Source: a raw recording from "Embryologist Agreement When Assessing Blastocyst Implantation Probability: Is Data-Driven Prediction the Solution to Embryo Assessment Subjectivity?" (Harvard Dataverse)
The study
The collection holds 143 time-lapse recordings, each of one human IVF embryo. The deposit's spreadsheets show that embryologists and a model graded the videos for implantation probability, and that three embryologists gave Gardner scores. There are no treatment or control groups.

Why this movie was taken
It is one recording of the many to be graded, not chosen for any particular event, and it may be uneventful. It shows one living embryo in a round culture microwell of a time-lapse incubator (EmbryoScope-type, inferred). Grey is label-free transmitted light at one focal plane; the large ring is the well wall. There are 481 frames, about 15 min apart, from 0.3 to 120.3 h on the instrument's clock (zero inferred to be insemination); frame 100 = 25.0 h, 200 = 50.1 h, 300 = 75.0 h, 400 = 100.0 h. No stimulus or treatment is recorded; insemination method, culture conditions, pixel size, this embryo's grade and its outcome are not given. Frames were resampled from 685, so a few repeat; a later part without the embryo was cut. The movie comes from compressed video, shrunk, with fixed contrast and no registration. Abrupt whole-field changes of position, focus or brightness are probably from the instrument or dish handling.

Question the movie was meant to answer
How does this embryo's appearance change over about five days, what changes occur and when, and what could an observer use to grade it?

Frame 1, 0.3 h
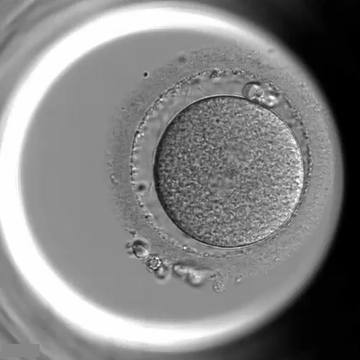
This is a single human egg, apparently just inseminated, whose next five days depend first on stores it made in the ovary. The large granular cell is packed with mitochondria, endoplasmic reticulum and maternal RNA and protein. Around it lie a fluid-filled perivitelline space and the zona pellucida, a glycoprotein coat that binds sperm and later holds the blastomeres together. Normally, sperm-triggered calcium oscillations complete meiosis II, two pronuclei form, and cleavage divides the cytoplasm without growth. In human embryos, the major wave of genome activation comes around the four- to eight-cell stage, followed by compaction and a blastocyst with inner cell mass and trophectoderm. The recording tests whether, and how punctually and evenly, this embryo passes those steps, which is what graders use.

Now the cell is undivided, with a smooth, round surface. Clear, lobed material beside it in the perivitelline space is probably the first polar body, perhaps fragmented, implying arrest at metaphase II or very recent activation. No definite pronuclei are visible; a faint, smoother round patch near the centre could be a local organelle cluster or a vacuole, and at 0.3 h is early for a pronucleus. Only a few probable cumulus cells cling outside the zona, so the egg was largely stripped, which suggests ICSI but does not prove it.

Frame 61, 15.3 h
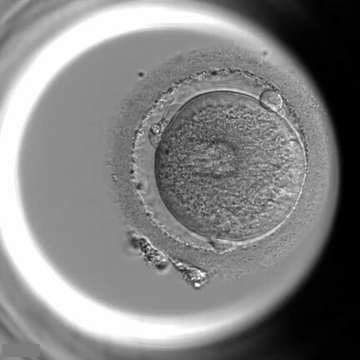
The egg has activated and become a zygote, still one cell but reorganised for its first division. A smooth, sharp-edged round area about a quarter of the egg's width shows at 0.6-2.1 h and fades by about 3 h. It precedes the end of meiosis, so it is more likely a vacuole, injected fluid or a surface dimple than a pronucleus. Between 1.8 and 2.1 h a clear body buds from the egg surface, away from the first cluster. This fits second polar body extrusion, finishing meiosis II, although both clusters later change shape, so which body is which stays uncertain.

The zygote lengthens by about 14% by 6.8 h and rounds up again at 10.1-10.6 h, probably through cortical contraction. Two separate smooth bodies, clear by about 9 h, draw together and meet by 11-12 h, where a cleft still divides the oval they form. These are very probably two pronuclei, with granular spots that may be nucleolar precursors; a third in another plane cannot be excluded. In other zygotes, sperm-centrosome microtubules and dynein draw pronuclei together. By about 10 h the granular cytoplasm has also withdrawn from the cortex, leaving a clear rim, probably as mitochondria and other organelles move inward. DNA replication would be expected now but cannot be seen.

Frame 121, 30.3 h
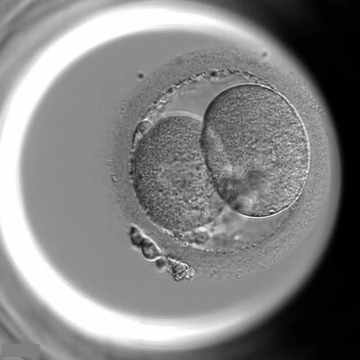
The zygote has completed its first mitosis and is now a two-cell embryo in a long interphase. The two pronuclei turn until one lies over the other, giving a single round outline at 16.6-18.1 h, then show as overlapping discs again at 18.6-19.1 h. Their outlines vanish between 19.3 and 19.8 h and granules fill the formerly clear cortex, which fits nuclear envelope breakdown and organelle redistribution at mitotic entry.

The cell elongates at 21.6 h and is two cells by 21.8 h, presumably cut by an actomyosin ring. In one ICSI series, transferred blastocysts averaged 24.8 h for pronuclear fading and 27.2 h for two cells (PMC4074839), so both steps are early here if the clock starts at insemination. Both daughters first have clear cortical zones. At 23.5-24.5 h the front daughter folds into a deep notch without dividing, and smooths out by 25.3 h. Blastomere movement after first cleavage averaged 3.8 h in other human embryos (PMC6521525) and here probably reflects cortical remodelling rather than a failed division. Granules largely refill the cortex by 27.8-30.3 h, and a smooth patch in one daughter from 25.3 h is probably a re-formed nucleus.

The blastomeres look broadly similar in size, though overlap prevents fair comparison. Small bodies near the cleft are probably limited fragmentation or displaced polar bodies.

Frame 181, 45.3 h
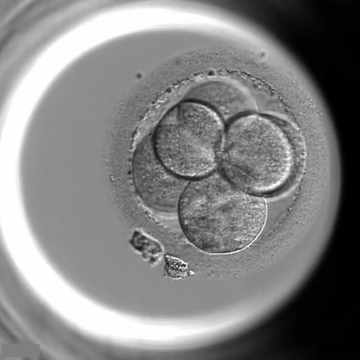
The embryo has completed its second round of cleavage and is partway through its third. Both blastomeres divide between 30.3 and 32.8 h, giving four cells at different depths, so their mitoses are closely synchronised and, as with the first cleavage, somewhat early for human IVF embryos. The four cells then hold steady until 40.3 h, an interphase in which DNA replication would be expected.

The third round is staggered. By 42.8 h the deep cell has split in two, and by 45.3 h the uppermost cell has too, leaving probably six cells. The new pair still meet at a puckered junction, probably the recent cleavage site. The left and lower cells remain undivided and larger, so the present size inequality reflects timing rather than unequal division. A round outline in the lower cell at 42.8 h is possibly its nucleus.

The cells stay round and distinct, showing no compaction. The bodies beside the earlier cleft are no longer obvious; they may be hidden or reabsorbed, so fragmentation looks low in this plane.

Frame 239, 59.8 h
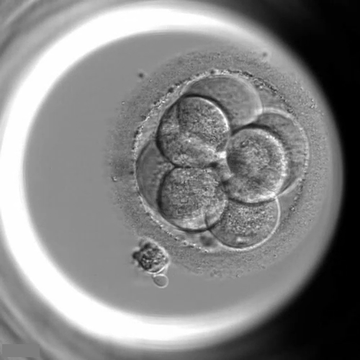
The embryo has settled at the end of its third cleavage round, with at least seven cells and possibly an eighth hidden beneath. The large lower blastomere divides between 45.3 and 47.8 h into two similar daughters, supporting the earlier reading that its size reflected delayed division. The deep left cell shows no clear split, so it may still be undivided or may cover a sister.

No further division is evident through 59.8 h, fitting a longer interphase. In other human embryos, major genome activation and replacement of maternal transcripts occur around now; neither can be seen here. A round outline in the right-hand cell at 59.8 h is probably its nucleus.

The upper and lower left cells press along a flattened border, suggesting some adhesion, but outlines remain distinct and this is not compaction. A small body beside the lower cells from 50.0 h is probably a fragment or displaced polar body. Blebbing outside the zona belongs to probable cumulus cells, perhaps dying, and does not count as embryo fragmentation.

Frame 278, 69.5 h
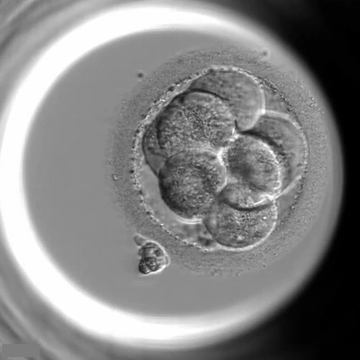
The embryo spends these ten hours rearranging its blastomeres rather than clearly dividing, in what looks like the long interphase after third cleavage. Between 62.5 and 62.8 h the deep left cell comes forward as a single rounded cell, close in size to its neighbours and clearly smaller across than the left cell of the four-cell stage. That makes it more likely to be a third-cleavage daughter, with its sister hidden, than an undivided cell, so eight cells is plausible though seven is all I can count. It then slips back behind the upper left cell.

The uppermost cell looks smaller and sharper at 66.5-67.8 h but is broad again from 68.0 h, so a shift in shape or depth is safer than mitosis. An arc crosses the lower part of the right-hand cell from about 63.5 h and stays there to 69.5 h without a furrow deepening, so it is probably overlap with the cell below, not cleavage.

By 69.5 h the left-hand cells have drawn inward and their shared border has blurred, opening perivitelline space outside them. This may be early adhesion, in other embryos mediated by E-cadherin and cortical actomyosin, but most outlines remain distinct, so compaction is not established. Fragmentation stays low.

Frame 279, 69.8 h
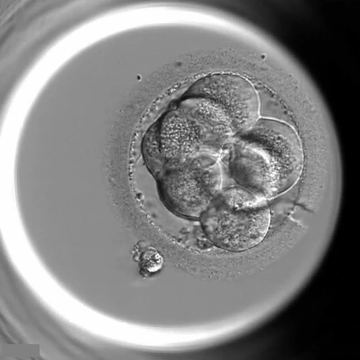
The zona pellucida now has an apparent breach through its full thickness, next to the perivitelline space between the right-hand and lower blastomeres. The coat looked continuous there at 69.5 h, but at 69.8 h a gap with sharp, facing edges crosses it. A blastomere could not plausibly cut this in 15 minutes, and no cell is pushing against the site. Together with the abrupt shift in position and focus, this suggests the dish was handled and the zona deliberately opened, probably by laser-assisted hatching, though no such treatment is recorded and refocusing could have revealed an earlier defect.

The embryo keeps the same arrangement, with no clear division, lysis or cell loss, so it shows no immediate damage. The softer inner borders cannot be read as compaction across this focus change. Small bodies near the lower cells are clearer, but fragmentation still looks limited. In other embryos, such an opening lets a blastocyst herniate early, before expansion thins the zona, so later hatching here may not reflect unaided ability.

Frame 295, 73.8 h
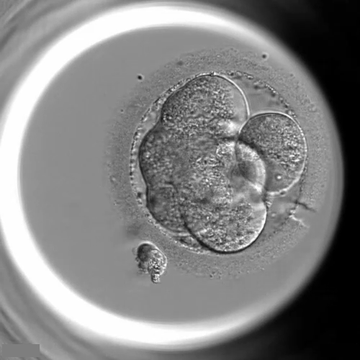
The embryo has probably begun compacting, unevenly. From 70.5 to 73.0 h the boundaries among the left, central and lower blastomeres fade into one granular mass, and the notches between their outer surfaces become shallower. This happens gradually, without an abrupt refocus, so it is stronger evidence than the softening at 69.8 h. In other embryos, E-cadherin contacts and cortical actomyosin tension pull cells together in this way. The lobed outline shows that compaction is still incomplete. Its timing is ordinary: transferred blastocysts in one series had nine or more cells or partial compaction by 73.5 h on average (PMC4074839), so this embryo's lead at the first cleavages has probably been spent in the long pause.

The right-hand blastomere does the opposite: between 73.0 and 73.8 h it becomes rounder and its border with the mass sharpens. It may be rounding for mitosis or may simply have weaker adhesion. No cleavage is visible, and blurred borders now make counting unreliable.

A small refractile body between the upper and right-hand cells from 71.0 to 73.0 h is probably a fragment or bleb, no longer distinct at 73.8 h. The zona breach persists without widening, so it is a lasting defect; no cell enters it.

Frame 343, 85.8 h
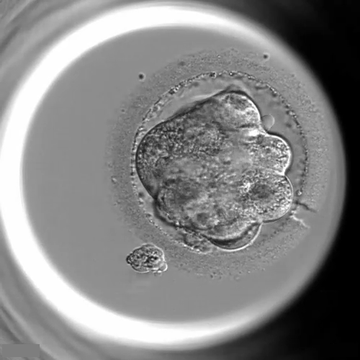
The embryo passes through part of a staggered fourth cleavage round, loosens its early contacts, then compacts again more strongly. The right-hand blastomere, rounded since 73.3 h, divides between 74.5 and 74.8 h into one daughter in focus and one lying deeper, so its rounding was mitotic. The lower blastomere rounds up at 77.8 h and divides between 78.5 and 78.8 h. By 80.3 h a smaller cell also stands out from the large uppermost one, possibly a third division.

The faded borders survive the first of these divisions, but between 78.8 and 80.0 h they return as sharp outlines and cells slide past one another, so the compaction noted at 73.8 h was reversible. In other embryos, cells entering mitosis round up and temporarily weaken their grip on neighbours; here one such cell was not enough to open the mass.

By 81.8 h the borders blur again. A large left-hand cell bulges out at 83.8 h, then by 85.8 h is drawn into the mass along a straight, taut edge, leaving perivitelline space outside it. Cortical actomyosin tension probably drives this. Smaller lobes on the opposite side remain distinct, so this is an incomplete morula, and its cells can no longer be counted. A small clear body outside the mass at 85.8 h is probably a bleb or fragment. A lobe now lies beside the zona breach but has not entered it.

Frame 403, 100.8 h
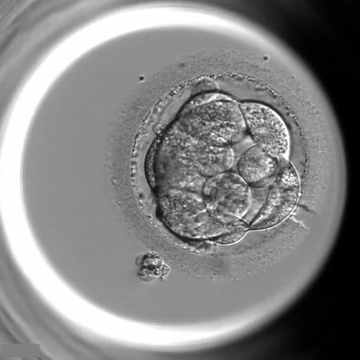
The embryo has completed most of its compaction and is probably starting to cavitate. Its lobes are still shifting at 88.3 h, and at 90.8 h a granular cell bulges out on the left. By 93.3 h that bulge is drawn back in, and through 98.3 h the outline becomes rounder and smoother, so the morula is holding together better than during the reversals before 85.8 h.

By 100.8 h smooth, clear spaces separate several rounded inner cells, and beside the zona breach a cell has flattened into a crescent over one space. This fits early blastocoel fluid under a forming trophectoderm. In other embryos, outer cells seal with tight junctions and pump sodium inward, and water follows. Large vacuoles are an alternative, and cell identity is unproven. The zona has not thinned, so expansion has not begun.

A small granular body stays outside the mass from 90.8 to 98.3 h, probably an excluded fragment or small cell. The crescent cell abuts the breach but does not herniate.

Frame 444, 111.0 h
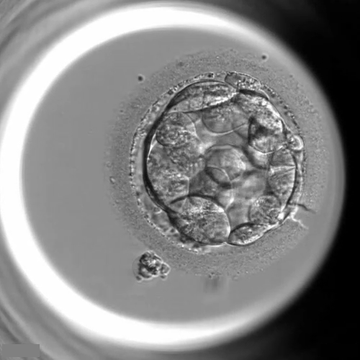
The embryo has become an early blastocyst, filling its cavity in cycles rather than steadily. The fluid spaces seen at 100.8 h persist at 102.5 h, are largely lost from view as the mass closes up at 104.3 h, and return by 107.5 h. The embryo shrinks from the zona again at 109.3 h, then refills by 111.0 h to occupy most of the space within it. This reversal supports fluid-filled blastocoel over fixed vacuoles. In other blastocysts, sodium pumping draws water in, while leaking junctions or actomyosin contraction let it out; which failed here is unknown.

By 111.0 h the outer cells form a thin, nearly continuous rim, probably trophectoderm. The single crescent cell beside the breach has given way to several smaller profiles, perhaps through division. Rounded cells cross or line the cavity, but no compact inner cell mass is distinguishable, and some outer cells remain large.

Small bodies excluded from the mass, probably fragments or arrested cells, are squeezed against the zona. The zona has not clearly thinned, and nothing herniates through the breach.

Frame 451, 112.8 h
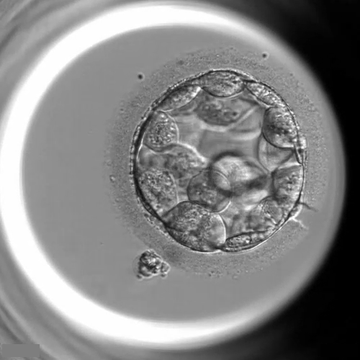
The blastocyst is refilling steadily, without another collapse, and the swelling cavity presses its wall against the zona. Its diameter grows by roughly a tenth, implying about a third more volume if it stays near spherical, and the perivitelline gap almost disappears. This fits sodium-driven water entry through a trophectoderm now sealed well enough to outpace leakage. The zona still shows no clear thinning, so the embryo has mainly used up spare room; the excluded bodies are flattened or no longer distinct.

As the wall stretches, several outer cells spread along it and the fluid spaces between inner cells widen. A smooth central cell stays joined to the opposite wall by a dark band, probably a stretched contact or process, though an out-of-focus cell could look similar. At 112.8 h the upper rim shows several separate profiles, perhaps from rearrangement. Granular cells still cluster on the left and below, but none form a definite inner cell mass. The wall meets the zona breach without herniating.

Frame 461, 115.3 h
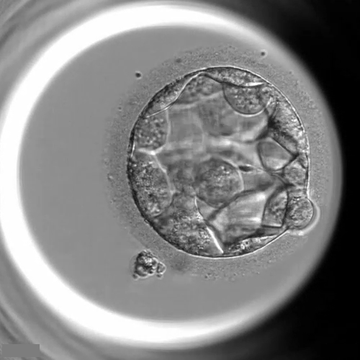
The blastocyst leaks, refills and then begins to herniate through the zona breach. Within about 15 minutes, from 113.3 to 113.5 h, the cavity partly collapses: the wall pulls away from the zona and the cells near the breach thicken and bunch together. Refilling takes about an hour or more, with the wall against the zona again by 114.8 h. Fast loss and slow recovery fit a brief junctional leak or actomyosin contraction, followed by ion-driven water entry. By 115.3 h the embryo is slightly wider than before the collapse, and its outer cells are flatter.

Between 114.8 and 115.3 h a granular, probable trophectoderm cell bulges into the gap, capped by a clear rim that may be a bleb. Cavity pressure probably pushes it through this weak point while the zona remains thick elsewhere, so this is early herniation, not unaided hatching.

The strand to the central cell reappears after refilling, supporting a stretched contact. That granular cell lies near others, but no definite inner cell mass is visible.

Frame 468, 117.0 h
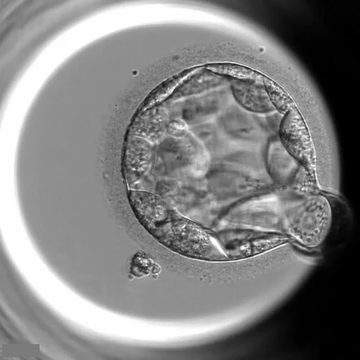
The blastocyst keeps inflating while its wall is forced out through the zona breach, with neighbouring cells passing one behind another. Between 115.3 and 115.8 h the first granular cell advances and its clear cap swells into a broad dome, like a large bleb or a thin, fluid-filled cell. By 116.3 h that cell lies outside the zona, and the one behind it slides into the gap, its outer face bulging outward by 117.0 h. The two stay pressed against each other along a curved border, so they may still be joined as one epithelium. The second cell's central clear area ringed by granules is probably a nucleus surrounded by organelles. The first cell's fate is hidden in the well's shadow.

The embryo within the zona also widens by roughly 8% without collapsing, so the trophectoderm seal has held and cavity pressure probably drives herniation. The zona is pushed outward without obvious thinning.

The strand to the central cell becomes beaded but can still be traced, as a bright-edged, lobed profile appears among the left-hand cells. The contact may be thinning as the cell is drawn aside, although a focus shift could look similar. That loose cluster is a possible, unproven inner cell mass.

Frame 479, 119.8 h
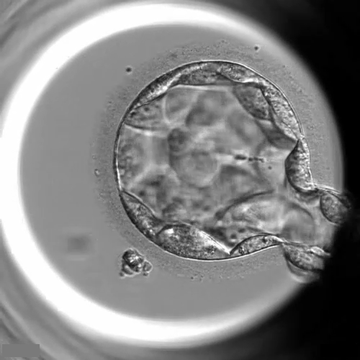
The blastocyst is now herniating as a connected sheet, with part of its cavity wall bulging through the breach as a pouch. At 117.5-118.0 h the cell in the gap still sits behind a clear cap. By 118.8 h a thin wall loops outside the zona around a clear space, and by 119.8 h granular cells flank a wider neck apparently open to the cavity. The herniating cells are therefore probably linked trophectoderm.

The embryo inside the zona barely widens, so added fluid probably enters the pouch. The wall cell above the breach slides toward the neck, suggesting the epithelium is being drawn out. Between 119.3 and 119.8 h the embryo also shifts away from the nearby well wall by about 6% of its width, perhaps because the pouch pushes against it.

The beaded strand persists, so the contact with the central region has probably not broken. Polygonal borders replace the left-hand cluster, probably flattened trophectoderm seen face-on. The inner cell mass remains unproven, so graders would see advanced herniation but few, large outer cells.

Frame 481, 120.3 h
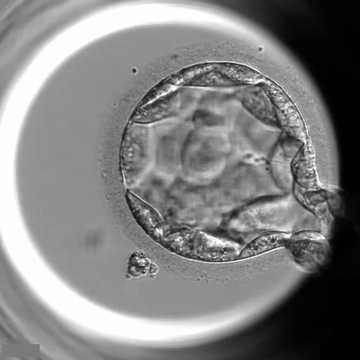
The herniated pouch partly deflates in the last half hour, while the blastocyst inside the zona stays expanded. Most of the change comes between 119.8 and 120.0 h: the thin outer wall draws back, a cell from the upper edge of the breach slants across the neck and narrows it, and the flattened cell at the lower edge rounds into a ball. At 120.3 h this arrangement holds. Fluid probably leaked from the pouch, or its cells contracted, letting stretched trophectoderm recoil; the well's shadow and a small change of focus or tilt limit this reading. The wall elsewhere still presses on the zona, so this is not a general collapse. The embryo also moves back toward the well wall, supporting the idea that the pouch had pushed it away.

The beaded strand bends but persists. A grader would see an expanded, herniating blastocyst with a sparse, large-celled trophectoderm and a rounded central profile, but no definite compact inner cell mass; the assisted-looking breach makes hatching weak evidence of vigour.

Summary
A human zygote divides its stored cytoplasm without growing, then its cells adhere, seal into an epithelium and pump fluid. This egg budded a probable second polar body at about 2 h, and two probable pronuclei met by 11-12 h and faded at 19.3-19.8 h. It cleaved to two cells at 21.8 h, with a deep transient notch in one, and to four by 32.0 h. Staggered divisions gave at least seven cells by 46.8 h, followed by a long pause. The zona showed a breach at 69.8 h, probably made during handling. Contacts tightened from 70.5 h, loosened at 78.8-80.0 h during staggered fourth-round divisions (from 74.8 h), then tightened again, giving a rounder morula by 98.3 h. Fluid spaces appeared by 100.8 h, and an early blastocyst by 111.0 h. Presumably driven by ion transport, the cavity expanded between abrupt collapses at 109.0-109.3 h and 113.3-113.5 h. From 114.8 h its wall herniated through the breach, forming a pouch that partly deflated by 120.0 h while the main cavity stayed expanded.

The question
The movie answers this partly. It clearly shows the order and timing of cleavage, compaction, cavitation and herniation (frames at 21.8, 32.0, 46.8, 85.8, 100.8, 111.0 and 115.3 h). A grader could use two probable pronuclei, early first cleavages, low apparent fragmentation, staggered third round, unstable compaction, cavity expansion with collapses and, at 120.3 h, a sparse, large-celled trophectoderm. Two and four cells came some 5 and 8 h before the averages for transferred blastocysts in one series, but compaction at about 73 h did not lead it (PMC4074839); this depends on clock zero being insemination. The movie does not settle exact cell counts after 59.8 h or inner cell mass quality: the rounded central profile is not a proven compact mass. Herniation is weak evidence of vigour because of the breach. Implantation potential cannot be judged from this recording alone.

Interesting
First, compaction reversed at 78.8-80.0 h as the lower cell divided, although a division at 74.8 h had left the mass closed. Mitotic rounding may therefore loosen neighbours only when enough cells divide together. The reversal is fairly certain, the cause tentative. Imaging E-cadherin, myosin and chromosomes together in donated research embryos would test it.

Second, the cavity twice partly collapsed within about 15 minutes but took an hour or more to refill, suggesting a junctional leak or contraction followed by pumping. The timing is well supported, the mechanism is not. Tracer dye entry would test leakage, myosin inhibition contraction, and ouabain, which blocks the sodium pump, refilling.

Third, trophectoderm herniated at the breach while the zona elsewhere stayed thick, so a local opening may set where and when hatching starts. The site is certain, but whether the breach was deliberate is not; clinic records could settle that. Comparing sibling embryos with and without openings, while measuring cavity pressure, would test whether the opening lowers the pressure needed.

